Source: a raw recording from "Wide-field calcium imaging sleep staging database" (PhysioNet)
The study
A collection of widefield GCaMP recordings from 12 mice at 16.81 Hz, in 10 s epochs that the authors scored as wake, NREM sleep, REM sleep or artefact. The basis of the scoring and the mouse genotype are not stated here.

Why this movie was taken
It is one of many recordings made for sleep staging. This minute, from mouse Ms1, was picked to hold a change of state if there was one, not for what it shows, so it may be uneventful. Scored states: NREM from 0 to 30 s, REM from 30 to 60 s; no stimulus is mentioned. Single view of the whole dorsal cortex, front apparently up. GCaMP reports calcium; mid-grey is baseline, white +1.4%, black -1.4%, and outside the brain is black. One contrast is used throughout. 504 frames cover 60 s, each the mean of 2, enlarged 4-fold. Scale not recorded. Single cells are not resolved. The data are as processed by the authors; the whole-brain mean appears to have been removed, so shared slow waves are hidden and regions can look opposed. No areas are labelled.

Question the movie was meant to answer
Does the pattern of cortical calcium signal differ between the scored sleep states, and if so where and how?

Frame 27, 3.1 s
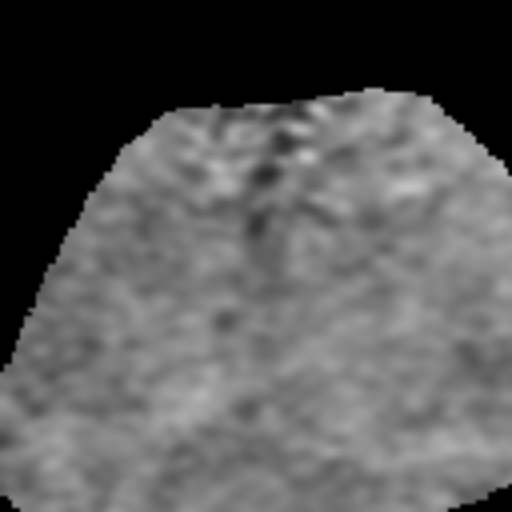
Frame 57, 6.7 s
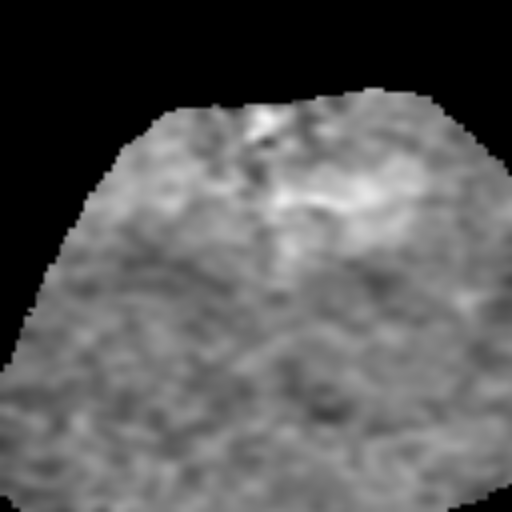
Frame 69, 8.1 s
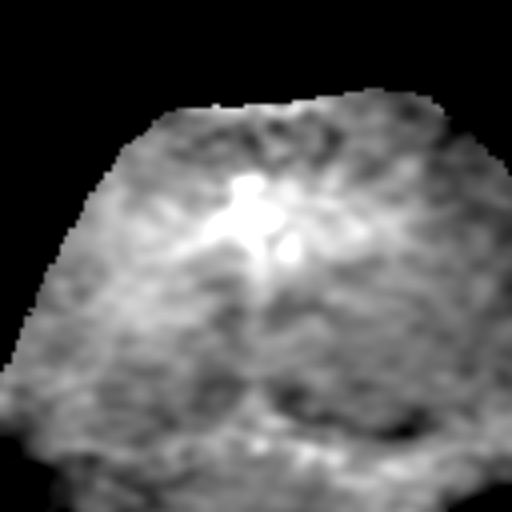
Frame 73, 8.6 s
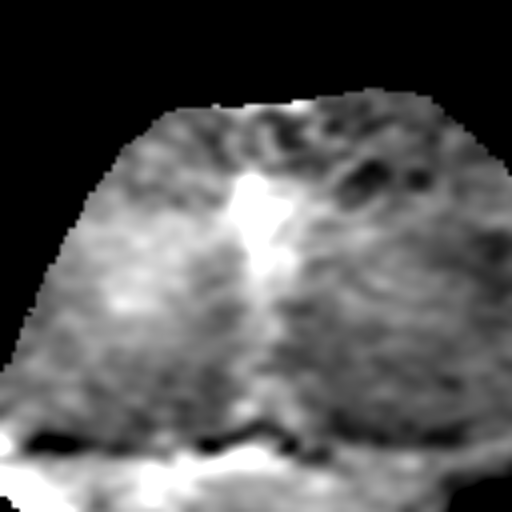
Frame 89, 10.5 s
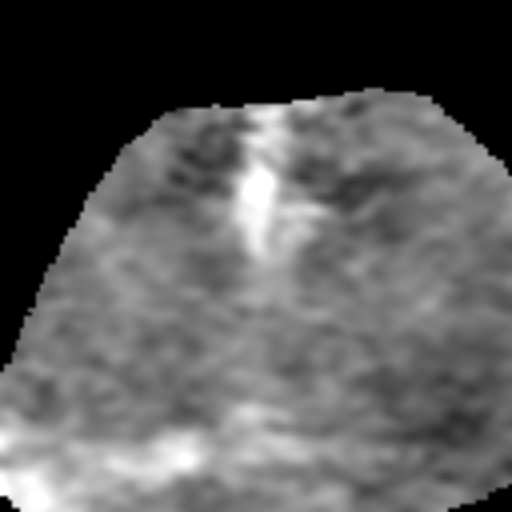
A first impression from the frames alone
The venous tree changes sign between events and may report the whole-brain signal that was removed. Seen: at 3.3 s, as middle and posterior cortex jumps up, the sagittal midline, its right branch and the posterior border go dark. At 8-12 s and 17-19 s the same tree is bright, while much of middle cortex is slightly low. Inference: if a common mean was subtracted, pixels over blood with little GCaMP would show the negative of that mean. A dark tree would then mark a hidden cortex-wide rise, and a bright tree a hidden fall lasting seconds. This would offer an internal readout of shared slow waves or arousals that the movie otherwise hides. A real change in blood is the main alternative, and movement adds to the 8 s event.

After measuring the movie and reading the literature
Midline vein pattern brightens and dims over mouse cortex
Twice in one minute of recording from one sleeping mouse, a pattern shaped like the large veins over the brain turned bright for seconds, but the file cannot show whether this is a trace of the brain-wide signal removed in processing or a change in the vessels or their position.

Whether the vein-shaped pattern reports the removed brain-wide signal cannot be tested here: neither that signal, nor reflectance, nor muscle activity is in the file. What follows separates what is seen from what is inferred.

Seen: in one mouse, in scored NREM, the midline, its right branch and the posterior fork turn bright in 2 of 2 named events, at 8-12 s and 17-19 s. At the 17.1 s step, midline minus flanks is +0.60, +0.19 and +0.26% at front, middle and fork, against 0.06-0.15% spread in shifted controls. The two bright maps agree (r 0.72). The front midline saturates the display, so its size is a lower bound. The rear border brightens mainly on its left.

The change of sign is only partly there. At 3.3 s the midline darkens against its flanks, but the fork does not, and the branch and rear border fall no more than frontal cortex. By 4-4.9 s the front midline is brighter than its flanks. The front had begun drifting before the cortical jump. The local map is only weakly opposite to the bright ones (r -0.19).

Processing could have produced part of this. Mean removal forces everything else down when posterior cortex bursts, and forces middle cortex low beside a bright tree. Two-frame averaging limits timing to about 0.12 s. The minute was chosen for its state change. None of these would draw a vein-shaped pattern without a real difference between those pixels and cortex, though mean subtraction might turn such a difference into the pattern.

For the readout idea: midline and fork step together within about 0.3 s at 17 s, and fast midline fluctuation opposes middle cortex at zero lag. Against it: the right branch has no clear step; middle midline and fork do not share fast fluctuation in quiet NREM; the fast pattern is alike in REM; the dark event is not a mirror. A related pipeline regressed the mean, which would leave no linear trace. I give it about 30% as the main cause, and 10% as a usable readout.

Inferred and favoured (about 45%): a sudden optical change over the sinuses through displacement or venous pressure. Clear rear-edge movement supports it in 1 of 2 events; the 17 s event lacks it, and Ms2 brightens in REM rather than darkening. The nearest paper opened, PMC12119086, already shows vessel-shaped brightening in calcium-insensitive GFP.

The midline alone takes both signs above controls in 4 of 5 other movies, including an all-wake one, so it does not mark sleep. In these movies the midline is best masked or checked against reflectance. The source paper was not found.

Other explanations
(1) Inverted trace of a subtracted mean (the reader's idea), about 30%. For: four midline and fork boxes step together at 17 s; in the 0.6-3.6 Hz band the front midline goes, at zero lag, with the rear border and against middle cortex in both Ms1 movies mapped, less clearly in Ms6 (2 of 3). Against: right branch lacks the step; local templates of middle midline and fork do not co-vary beyond controls in this band in quiet NREM (0.07; controls up to 0.16), though front and middle do (0.49); seed maps are alike in NREM and REM; the 3.3 s event is not the 17 s tree inverted. Neutral: midline band SD 0.058 NREM, 0.060 REM, where cortex also barely differs (0.083, 0.078); Ms6 midline 0.116 v 0.086, cortex 0.128 v 0.097, fits a leak or light scattered from flanks. A related pipeline regressed the mean, which leaves no linear correlation with it over the fitted window; this dataset's method is unknown.
(2) Slow blood-volume change alone, about 15%. Fits plateaus, 1-2 s decays and slow drift; against it, the 0.13 s onset, when HbO2 began about 2 s after a stimulus in PMC5648115.
(3) Medial cortical activity, about 10%. Could fit the midline, especially Ms6; does not explain fork and rear border.
(4) Noise: rejected by shifted-column controls. Display clipping hides peak size but does not create the tree.

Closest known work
Nearest: PMC12119086 (opened): same - vessel-shaped brightening at behavioural onset, attributed to vasoconstriction, sagittal sinus suspected of affecting ACC; differs - GFP control, two-photon for vessel shadows, locomotion, no sleep, no removed mean. Left as new: only a description of sinus-shaped events in scored NREM in this dataset (2 events, 1 mouse). 
PMC5648115 (opened): GCaMP6 widefield at 16.8 Hz, ratiometric blood correction, mean regressed from each pixel; no sinus readout in passages read. 
PMC9896098 (opened): haemodynamic widefield after mean regression has higher spatial roughness along the venous sinuses; statistics paper, no events. 
PMC7758068 (opened in part): large blood-volume increases in NREM and REM; no sinus passage found. 
PMC8291975 (abstract only): microarousals on a ~50 s rhythm in mouse NREM; no vessel imaging.

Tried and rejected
Staggered clearing as proof against one shared waveform: raw half-times ran rear to front (11.8 to 13.4 s; 19.1 to 20.9 s), but the order changed after subtracting flanks, so dropped. NREM-REM difference in fast midline power: uninformative in Ms1 because cortex barely differs. Fast front-middle co-variation is equal in NREM and REM (0.49 each); it does not favour hidden slow waves. Low middle cortex as evidence of a hidden fall: partly forced by the near-zero frame mean. Not run: onset fit for the 8 s event, where movement confounds it; whole-tree count in other movies.

